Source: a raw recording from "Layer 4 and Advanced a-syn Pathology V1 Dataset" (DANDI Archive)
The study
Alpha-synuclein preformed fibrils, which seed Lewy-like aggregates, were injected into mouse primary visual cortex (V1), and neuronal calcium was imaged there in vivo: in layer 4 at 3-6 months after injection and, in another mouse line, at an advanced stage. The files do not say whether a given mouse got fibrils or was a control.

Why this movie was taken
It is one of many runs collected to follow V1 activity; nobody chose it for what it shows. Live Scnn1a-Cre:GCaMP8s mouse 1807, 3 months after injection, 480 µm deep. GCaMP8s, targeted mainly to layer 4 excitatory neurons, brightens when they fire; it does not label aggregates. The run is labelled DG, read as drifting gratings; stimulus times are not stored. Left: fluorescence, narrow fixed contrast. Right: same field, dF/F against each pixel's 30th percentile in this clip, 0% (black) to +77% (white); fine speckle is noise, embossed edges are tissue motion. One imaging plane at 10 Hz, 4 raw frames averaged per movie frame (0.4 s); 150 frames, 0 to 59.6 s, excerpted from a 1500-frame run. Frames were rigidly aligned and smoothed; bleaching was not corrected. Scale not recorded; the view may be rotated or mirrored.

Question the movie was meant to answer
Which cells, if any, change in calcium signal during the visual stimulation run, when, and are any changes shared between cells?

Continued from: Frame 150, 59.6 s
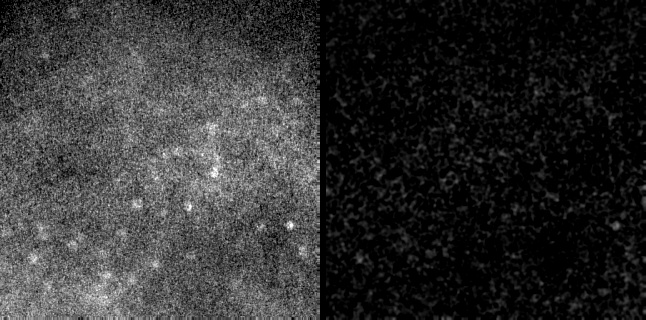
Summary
Layer 4 excitatory neurons of V1 receive thalamic input, excite one another and relay signals mainly toward layer 2/3. Spiking admits calcium, which GCaMP8s reports as a fast rise and decay. In this clip activity stayed selective. From 0 to 26 s one neuron was elevated almost continuously, often saturating the dF/F scale. Below it, two group cells rose together near 6.0, 8.0, 10.4 and 13.2 s and from about 16.8 s, then separated by 19.6 s, with the upper cell staying active alone. Two lower-right cells overlapped near 3 s but later took turns. Recruitment was broadest at 21–25 s, when one lower-right cell saturated and several left-side cells were strong. Between 25.6 and 26.8 s most of the way, and by about 30 s fully, the tissue shifted through the imaging plane and did not return before the clip ended. The pair and far-left cells lost even their resting images, while other cells came into view. A quiet phase followed, then brief bouts in scattered cells: near 39.6–42 s, 43–50 s and 54–58 s.

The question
Partly answered. Individual cells clearly change within each half: the upper group cell at 16.4 s; lower-right cells at 19.6 s and 22.4–25.2 s; the central and lower-edge cells at 40.4 s; a right-edge cell at 44.0–46.4 s; and a lower right-edge cell alone at 48.0 and 56.0 s. The best shared change is the group pair's repeated joint rises, clearest at 6.0 s and 16.8–18.8 s. Corrected for haze, the pair's signals correlate moderately before 15.6 s (r about 0.47), but a distant cell tracks the lower member as well (r about 0.52), so focal motion could supply much of this. The wider overlap at 21–25 s is also partly shared, at a time of high haze. The drop after 26 s cannot be read as population silencing, because the plane moved then. Without stimulus times, grating drive cannot be separated from spontaneous firing.

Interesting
1. One neuron stays elevated for about 26 s. It may be unusually excitable or receive sustained drive that outlasts single gratings; slow calcium clearance is less likely. However, its dF/F baseline is set mostly after the plane moved, so some of the elevation may be resting fluorescence of a better-focused cell. Its fast dips and rebounds (35% to saturation at 16.0–16.4 s) suggest some changing activity, or brief focal motion. The full run with stimulus times, and electrophysiology, would test this.

2. The plane shift mimics a change of network state. Strong cells fade, new ones appear, and the sample seems to switch from sustained to sparse. In mouse V1, axial shifts of a few micrometres can create such signal changes and can follow running [PMC7318612]. Lasting shifts in fine texture also occur in two other runs of this dataset, one of them spontaneous, so they need not be visual. I am confident of the shift, not of its cause. Running records, or a static reference label with a reference volume, would separate it from firing.

3. Haze often rises without strong somatic responses (37.6, 49.2, 54.4 s), and cells can fire while it is low (40.4, 48.0, 56.0 s). Neuropil may carry input or arousal signals that most somata do not follow, but axial motion is an equally good explanation. Pupil and running records plus a structural label could separate them.

